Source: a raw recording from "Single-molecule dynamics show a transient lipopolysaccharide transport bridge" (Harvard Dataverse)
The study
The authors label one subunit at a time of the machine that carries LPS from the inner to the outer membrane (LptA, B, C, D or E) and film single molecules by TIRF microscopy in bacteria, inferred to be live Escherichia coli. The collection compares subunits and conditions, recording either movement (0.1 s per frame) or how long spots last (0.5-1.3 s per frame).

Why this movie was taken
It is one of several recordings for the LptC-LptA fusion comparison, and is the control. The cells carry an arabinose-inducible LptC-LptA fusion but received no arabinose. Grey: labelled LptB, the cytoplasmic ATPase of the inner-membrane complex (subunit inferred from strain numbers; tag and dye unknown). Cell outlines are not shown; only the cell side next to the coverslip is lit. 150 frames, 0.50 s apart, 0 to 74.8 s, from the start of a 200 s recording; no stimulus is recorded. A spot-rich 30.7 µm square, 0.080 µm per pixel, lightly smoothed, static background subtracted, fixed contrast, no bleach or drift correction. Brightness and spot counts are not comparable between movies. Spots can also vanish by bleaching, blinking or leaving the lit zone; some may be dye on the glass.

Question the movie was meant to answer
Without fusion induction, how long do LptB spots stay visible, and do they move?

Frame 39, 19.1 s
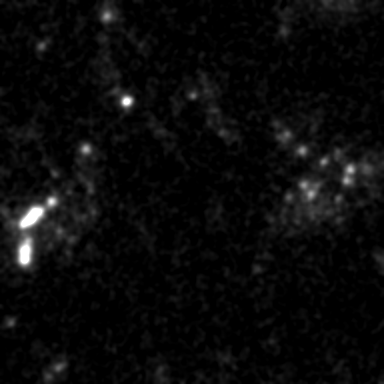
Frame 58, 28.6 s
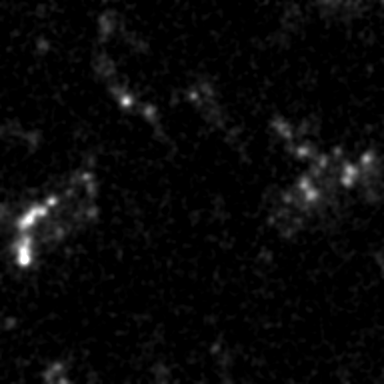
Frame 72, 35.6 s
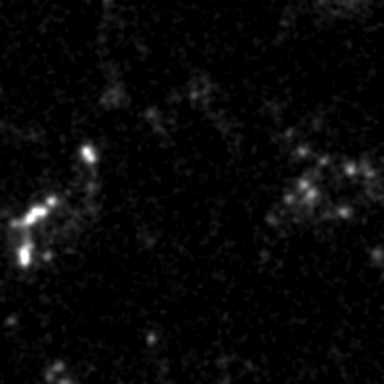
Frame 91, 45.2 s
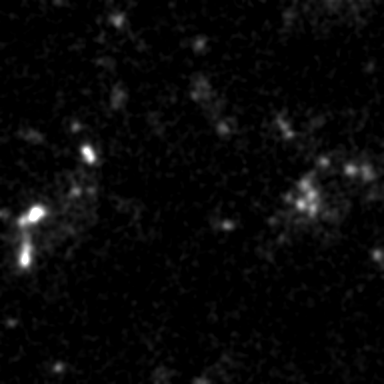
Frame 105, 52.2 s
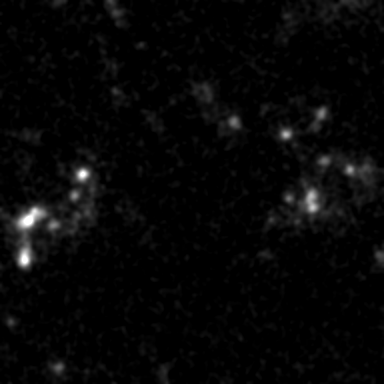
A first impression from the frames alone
A site is visited repeatedly for nearly 30 s before a bright LptB spot is held there to the end. Seen: weaker spots lie at about the same place in views at 19.1, 21.1, 34.1, 38.2 and 40.2 s. The area is a streak or blur around 42-46 s, then a brighter compact spot forms by 47.7 s and stays to 74.8 s without sideways movement. Inference: short visits may be failed or partial docking at a receptive site, and the long hold a completed bridge. That would give two classes of stop, short encounters and stable holds, at one place. Alternatives are one dim resident label throughout with a second molecule joining it, or mobile label confined by a narrow cell.

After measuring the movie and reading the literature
A second LptB label joins one already parked
In one bacterium the supposed repeat visits to one place are a dim label that stays put for about half a minute, until at least one more label, probably one seen stopped nearby, lands almost on top of it and the spot becomes more than twice as bright.

What could not be tested comes first: no later two-step loss can be sought because the recording stops at 74.8 s here, and no path is resolved at 0.5 s per frame. A chance estimate came out against any special attraction. All that follows is one event at one site.

LptB is the cytoplasmic ATPase of the inner-membrane part of the lipopolysaccharide transport machine. A stopped LptB spot may be a complex held in a bridge to the outer membrane. The first reader saw faint spots at one place in selected frames, then a bright one, and suggested failed dockings followed by success.

The full series shows no such visits. After a passage at 1-1.5 s the place is empty until about 14 s. From 16.6 to 46.7 s a dim spot is there in 61 of 61 frames, while the same test at nearby streak points finds signal in 6-13 of 61. The listed faint views sample one resident. This meets the reader's own refutation condition.

The 42-46 s blur is mostly two spots. A neighbour stands about 0.8 um away in 12 of 12 frames; then it is nearly gone in frame 95 and absent in frame 96 while the resident site brightens. The centre shifts 0.13 um against the small or opposite x shifts of five references, and the spot becomes elongated, ratio 1.21 against 1.00-1.02 for single references. Adding the resident improves the fit in 100 of 100 bootstraps. So at least one more label, probably the neighbour, landed within about 0.2 um, and the resident probably stayed. That was one of the reader's alternatives.

Against a simple pair: there is more light afterwards than before. The excess is slight by fixed-position fit (181 to about 186-207), a third by box flux, and larger by fitted volume. A third label, or a newcomer that brightened as it stopped, remains open.

Do earlier visits favour long holds? In six movies 58 of 123 long holds and 489 of 1108 short stops had an earlier stop there; odds ratio 1.17, z 0.82. A weak effect is not excluded. Dwells fit two exponentials, but tracking breaks can give that.

Is the meeting special? Eleven other stops were tracked in this arm, and a disc of this size is 1.5-5.5% of it, so one such landing by chance has odds of about 16-46%. Other step-ups occur in 2 of 5 other movies, mostly in a crowded one, and were not examined for a vanishing neighbour.

The source paper was not readable; a citing paper describes bridge lifetime as its subject. The event is real but ordinary: sampled frames of one resident looked like repeated visits.

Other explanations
1. Failed or partial dockings, then a completed bridge: about 3%. For: one passage at frames 3-4; odds ratio slightly above 1 (1.17, z 0.82), not distinguishable from none. Against: 0 of 61 dark frames.
2. Resident lost and replaced in the same frame by brighter label(s) 0.13 um away: about 8%. For: a replacement would explain the shift. Against: elongation and two-part fit, coincidence within 0.5 s.
3. One or more unseen labels arrive while the neighbour happens to bleach or leave: about 7%. For: excess light. Against: same-frame coincidence.
4. Same molecule brightens by depth or dye state: about 4%. Against: shift, elongation, neighbour loss.
5. Mobile label confined by a narrow cell: about 2%. Against: fixed centre for 31 s (per-frame SD 0.7-1.0 px).
6. Dye on glass, drift or focus: about 1%. Against: reference spots.
For the co-location itself chance is a sufficient account: 11 other stops were tracked in this arm, and a 2.4-3 px disc is 1.5-5.5% of its area depending on mask, so about 16-46% for at least one landing so close.

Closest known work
Nearest opened on the same machine: PMC12498426 (opened at matching passages). It cites the source paper (Tork 2023) for LPS binding stabilising the bridge and extending its lifetime. Same: bridges with finite lifetime. Differs: no site reuse or joining of labels in the passages read.
Nearest opened on the behaviour: PMC7060040 (opened at matching passages). Single KRas molecules in human cells halt and may cluster in about 70 nm immobilisation domains. Same: several molecules stopping in a small area. Differs: protein, cell, mechanism.
PMC10842706 (source): tried, not readable.
PMC8727689: opened at matching passages; bridge stability depends on LPS, by immunoblot. PMC12738788 and PMC10794137: opened at matching passages, structural. PMC13742822: opened, only 1786 characters, no match.
Left as new: one example of two or more LptB labels held within about 0.2 um, not beyond chance.

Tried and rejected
Tests the claim needs. Run: gap test with positive control; drift, elongation and two-part fit with single-spot references; chance landing estimate, which came out against recruitment; visits-before-holds, not significant. Not possible: two-step bleaching in the rest of the 200 s recording; a resolved path at faster frame rate. Not done: same-frame neighbour loss at the other step-ups.
The 7% prior-stop rate at control pixels is not a fair null because the mask includes halo. Complete dwells fit two exponentials better than one (uninduced 1.05 and 10.3 s, n 1331; induced 1.7 and 8.8 s, n 264), in favour of two classes of stop, but passing molecules and broken tracks are included. First version said the spot merely doubled: volume and box measures differ, 2.1 to 4.0-fold.
Processing: the excerpt is smoothed, enlarged 2x and background-subtracted with a static image. Smoothing merges spots closer than roughly 0.3-0.5 um and so hides whether the labels touch, but cannot make a step in time or shift one site alone. TIRF is one thin layer, not a stack projection, so labels at different depths can overlap. My averaged images show only mean positions; the gap and step results are per frame. The stage-one sampling of frames produced the appearance of repeated visits.

